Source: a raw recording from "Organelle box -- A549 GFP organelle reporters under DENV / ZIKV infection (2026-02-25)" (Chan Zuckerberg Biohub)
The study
Live A549 human lung adenocarcinoma cells, each well carrying one GFP-tagged organelle marker, were imaged in 3D every 6 h on a spinning-disk confocal. There were two uninfected wells, one Dengue-virus well and one Zika-virus well per marker.

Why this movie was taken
It is one uninfected control field (well B4) from a collection made to compare organelle reporters with and without infection; nobody chose it for what it shows. Left: GFP-tagged ATP1B3, a plasma membrane marker, as a maximum projection that may not span the whole cell depth, shown with gamma 0.7 and fixed contrast; the brightest parts can saturate. Right: label-free phase of the same field, one plane, reconstructed from brightfield. No virus was added to this well, and no nuclear or infection channel is shown. There are only 4 frames, at 0, 6, 12 and 18 h after the first; cells can move, divide or detach unseen between them. Scale 0.352 µm per pixel, so each panel is about 210 µm wide. Bleaching, drift and focus are not corrected. Fields of one well may overlap and are not independent replicates.

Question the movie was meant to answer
Without virus, do the ATP1B3 signal, cell shape and cell coverage change over 18 h, and if so how?

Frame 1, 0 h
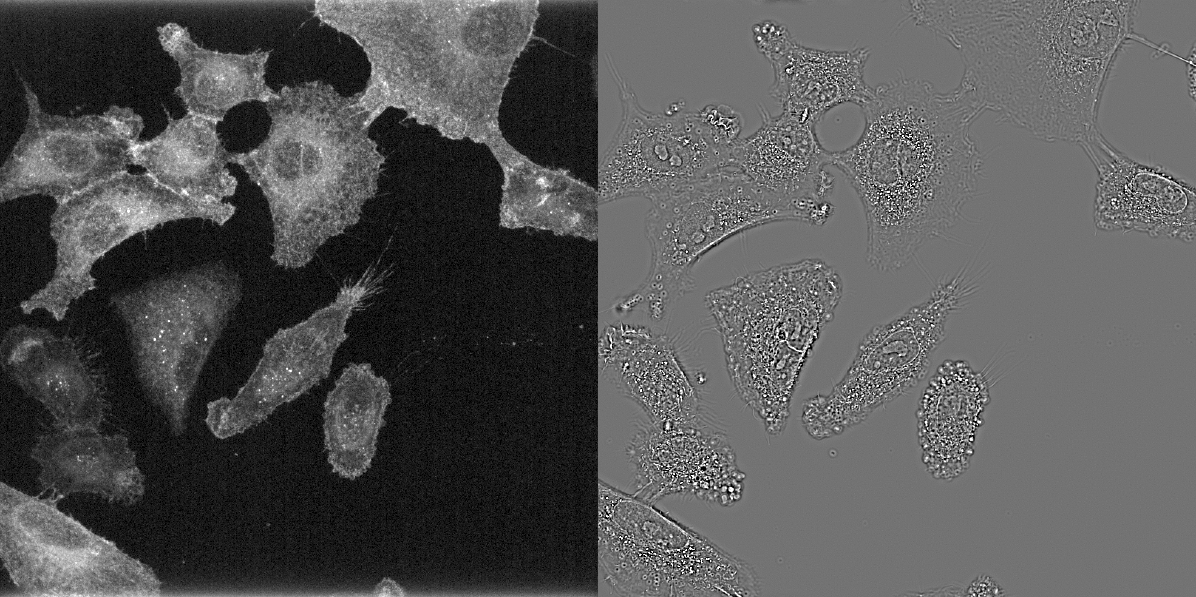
ATP1B3 is the β3 subunit of the Na⁺/K⁺-ATPase. From other work, β subunits help the catalytic α subunit fold, leave the ER and reach the cell surface, where the pump exports three Na⁺ and imports two K⁺ per ATP (PMC8192048). The GFP tag therefore reports where this subunit sits and how much is there, not pump activity. This virus-free well asks how much the marker, cell shape and coverage vary on their own.

The A549 cells are now subconfluent, attached and mostly spread, with much open substrate. ATP1B3 covers their surfaces, outlining ragged margins and filopodia and brightening at contacts within the upper cluster, where two membranes meet or overlap. Around the nuclei of several clustered cells it is brighter than over their flat edges, which could be membrane over a thicker cell body, or protein in the secretory and endocytic pathways. One elongated cell carries a brush of fine fibres at one tip, either retraction fibres or filopodia; a single frame cannot tell which. Faint dotted lines on bare substrate beside the small oval cell are probably membrane left by a migrating cell. That compact oval cell is already studded with round bodies in phase, either blebs or vesicles.

Cells already differ: the triangular one has diffuse signal and bright puncta but no membrane outline, though phase shows it spread and intact. It may express little tagged protein, with puncta that are endolysosomal or autofluorescent. Two nucleolus-bearing areas lie either side of a bright curved line in its phase image, so it may hold two nuclei.

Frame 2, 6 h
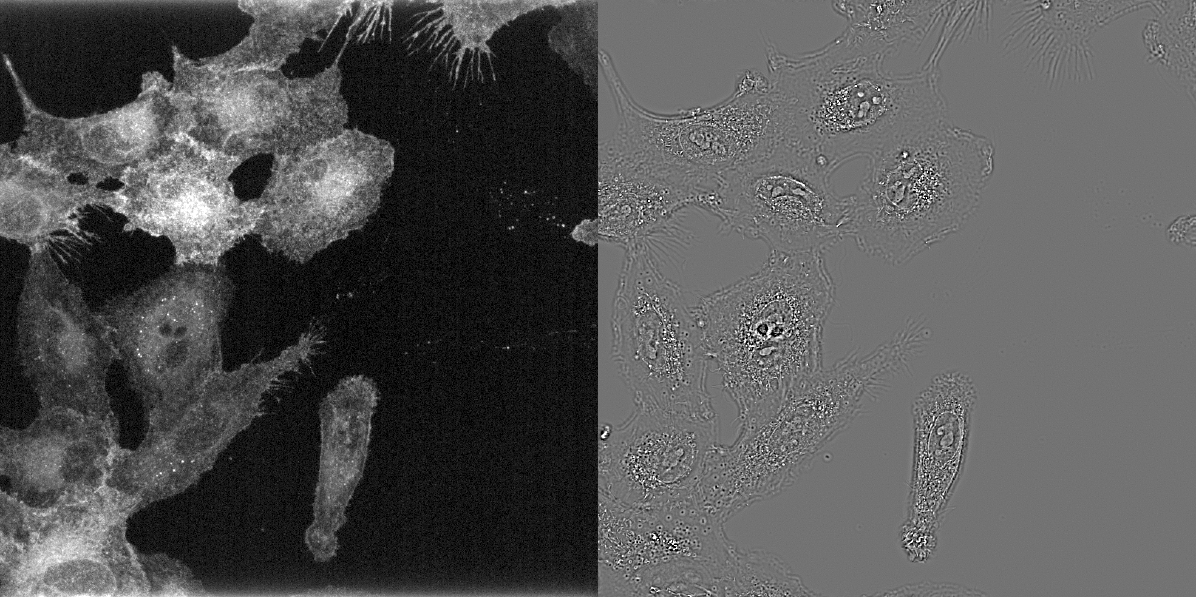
The cells have moved and regrouped rather than simply spread: cell-covered area barely changes (about 37 to 39%), because the left gains what the right loses. On the left, they now form a more continuous sheet, and the triangular cell touches both the cluster above and the elongated cell. On the right, the large cell and its neighbour have left their old positions, opening bare substrate. The old dotted trails are still within about 3 µm of where they were, so this is migration rather than stage drift.

The elongated cell's tip has pulled back, leaving puncta where its brush lay. That favours retraction fibres, which stay adhered as the cell body withdraws. Long ATP1B3-positive fibres at the top and fresh puncta where the right-hand cell sat fit the same process, so membrane carrying the pump subunit is being shed. The small isolated cell has instead stretched from about 42 to 70 µm and lost most of its round bodies, except at its narrow tail, so those bodies come and go with spreading.

ATP1B3 is brighter around the nuclei of several clustered cells, which could mean thicker, overlapping cells or more internal protein. The triangular cell still lacks a sharp outline and now has two round, signal-free bodies about 4 µm wide that stand out in phase, probably vacuoles. Identities within the cluster are uncertain after 6 h.

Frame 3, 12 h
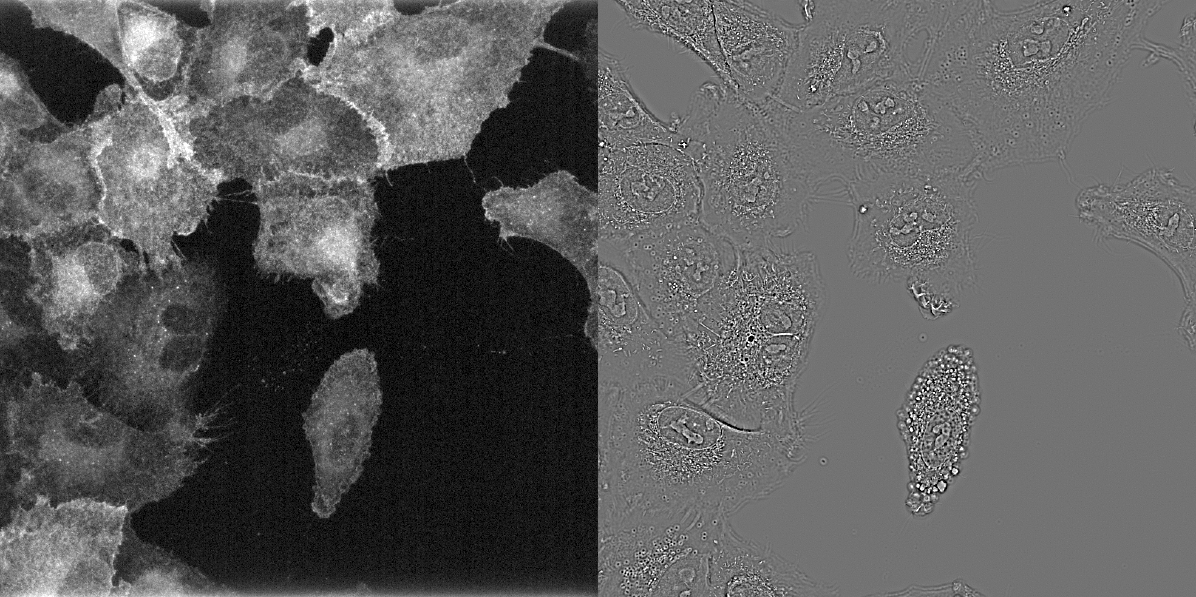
The A549 cells are remodelling the sheet again, mostly through migration and spreading, and now cover about 53% of the field, up from about 39%. A large flat cell now fills the space beside the upper cluster, and another has crept in from the right, re-covering ground vacated earlier. Bright ATP1B3 bands mark several margins where neighbours meet, fitting apposed or overlapping membranes. Thin ATP1B3-positive strands bridge a small gap, perhaps stretched as cells parted.

The long process beside the triangular cell is gone; faint puncta lie near its former path, and the probable same cell is broader with a short fringe. This again supports retraction with membrane left behind.

The dim, probably triangular cell now shows two large ovals that exclude signal and contain nucleolus-like detail in phase, so they are probably nuclei. The bright line between them resembles the one seen at 0 h, so the cell was probably binucleate from the start; a failed division in this interval is not needed, though an overlapping neighbour is not excluded. The small isolated cell has shortened to about 60 µm and broadened, and round bodies again fill it in phase as they did at 0 h. They come and go as the cell changes shape, which fits reversible blebbing or vacuolation better than progressive damage. It keeps its ATP1B3 outline.

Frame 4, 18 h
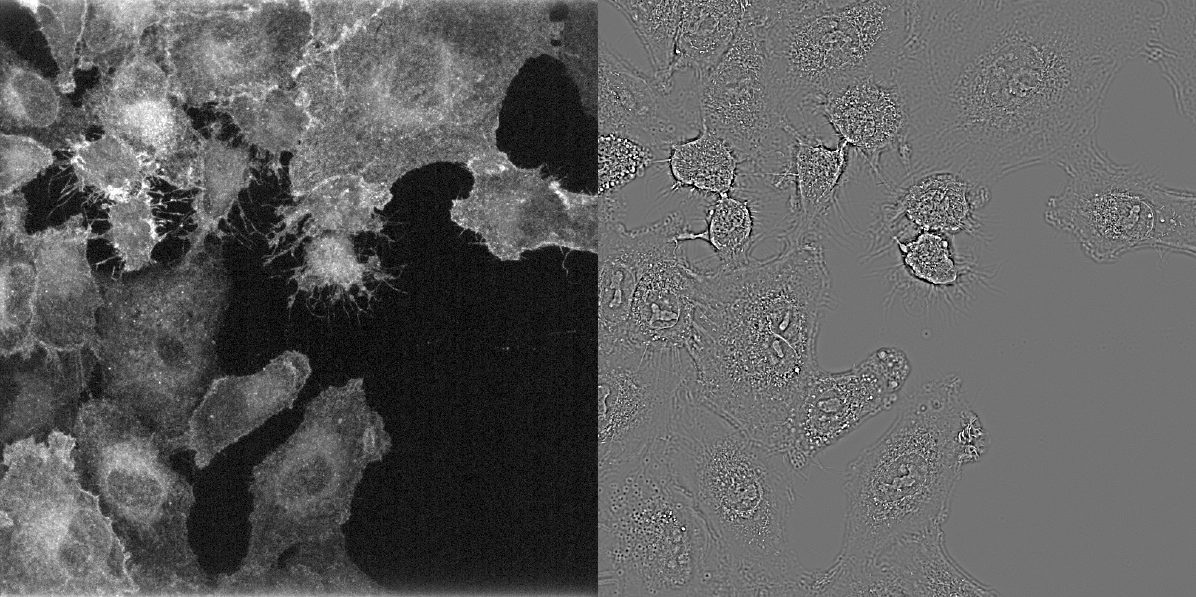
Several A549 cells have probably divided since 12 h. Three pairs of compact cells, each cell roughly 15–25 µm across and each pair meeting at a narrow waist, lie where broad cells with visible nucleoli lay before. Dense ATP1B3-positive fibres radiate from them, many crossing ground those cells covered at 12 h. In other cells, retraction fibres keep this old footprint through mitosis and daughters respread along them (PMC7614879). Another virus-free field of this well shows a similar fringed pair replaced by flat cells 6 h later. No division was caught here, so simple retraction remains possible. The compact bodies carry much the same ATP1B3 brightness as spread neighbours, with one brighter; their fibres and margins stand out instead.

Elsewhere, migration and spreading continue, and coverage reaches about 61%: the right-hand cell now meets the large flat cell, and a broad cell occupies formerly bare ground below. The small isolated cell is either this broad cell, which overlaps its old position, or the slender one beside the dim cell; both have fewer round bodies, weakening the stress reading. The dim cell keeps its diffuse, punctate signal. It shows one clear signal-free oval, but phase still shows two nucleolus-bearing areas beside a bright line, so two nuclei remain likely. Without virus, shape and local coverage clearly vary, while bare substrate remains.

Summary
The Na⁺/K⁺-ATPase needs its β subunit to reach the cell surface, so GFP-ATP1B3 maps pump-bearing membrane, although it does not measure pumping. At 0 h, the A549 cells were subconfluent, with ATP1B3 over their surfaces, protrusions and contacts and brighter around many nuclei. By 6 h, cells had regrouped: the left side became more continuous, while cells on the right left, and withdrawing edges left ATP1B3-positive fibres and puncta. By 12 h, a broad cell filled the space beside the upper cluster, and bright ATP1B3 bands marked several margins where membranes met or overlapped. By 18 h, three compact pairs with radiating fibres lay where broad cells had been, probably daughters respreading after mitosis, while neighbours kept spreading into open ground. Migration, adhesion, retraction and probable division thus continually rearranged the surface membrane without added virus. Six-hour gaps leave many identities uncertain, and no division was seen directly.

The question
The movie answers partly. Cell shape clearly changes: cells broaden, retract and, at 18 h, become compact with many fibres; one isolated cell stretched from about 42 to 70 µm and shortened again, its round bodies clearing and returning. Coverage rises from about 37% at 0 h and 39% at 6 h to 53% at 12 h and 61% at 18 h, although ground on the right was vacated by 6 h before being re-covered. Three other virus-free fields, two of them from another well, also rise (45 to 78%, 53 to 71% and 32 to 65%), so filling of open substrate is usual here. Cells cross the field edges, so spreading, entry and division cannot be separated. Typical ATP1B3 signal over cells stays nearly flat, while cells differ strongly; the brightest, largely perinuclear areas take their greatest share of the cell area at 6 h, without a steady trend. Thickness, projection depth and bleaching prevent conclusions about protein amount. A few possibly overlapping fields cannot define normal variation.

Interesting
1. Some ATP1B3 puncta on bare substrate stay nearly in place from 0 to 18 h, while others appear where cells withdrew. They are probably adherent membrane remnants (moderately sure). They could include migrasomes, but those lasted about 200 min on average in earlier work (PMC5674152), so the longest-lived puncta fit them less well (unsure). Faster imaging with a TSPAN4 marker and electron microscopy could test this.

2. The probable same dim cell keeps diffuse, punctate signal without a sharp outline throughout, and phase suggests two nuclei at 0, 12 and 18 h. Low reporter expression, faulty surface delivery or autofluorescence could explain the signal (identity moderately sure, cause unsure). Surface-versus-total ATP1B3 staining, LAMP1 labelling, a DNA stain and an untagged control would separate these.

3. Three compact pairs appear together at 18 h, on ground held by broad cells at 12 h. They may be recent daughters whose ATP1B3-positive retraction fibres guide respreading, as shown in other cells (PMC7614879) (division moderately sure, guidance untested here). Shared timing could reflect related lineages or chance. Imaging every 5–10 min with a histone marker, lineage tracking and laser cutting of the fibres would test this.

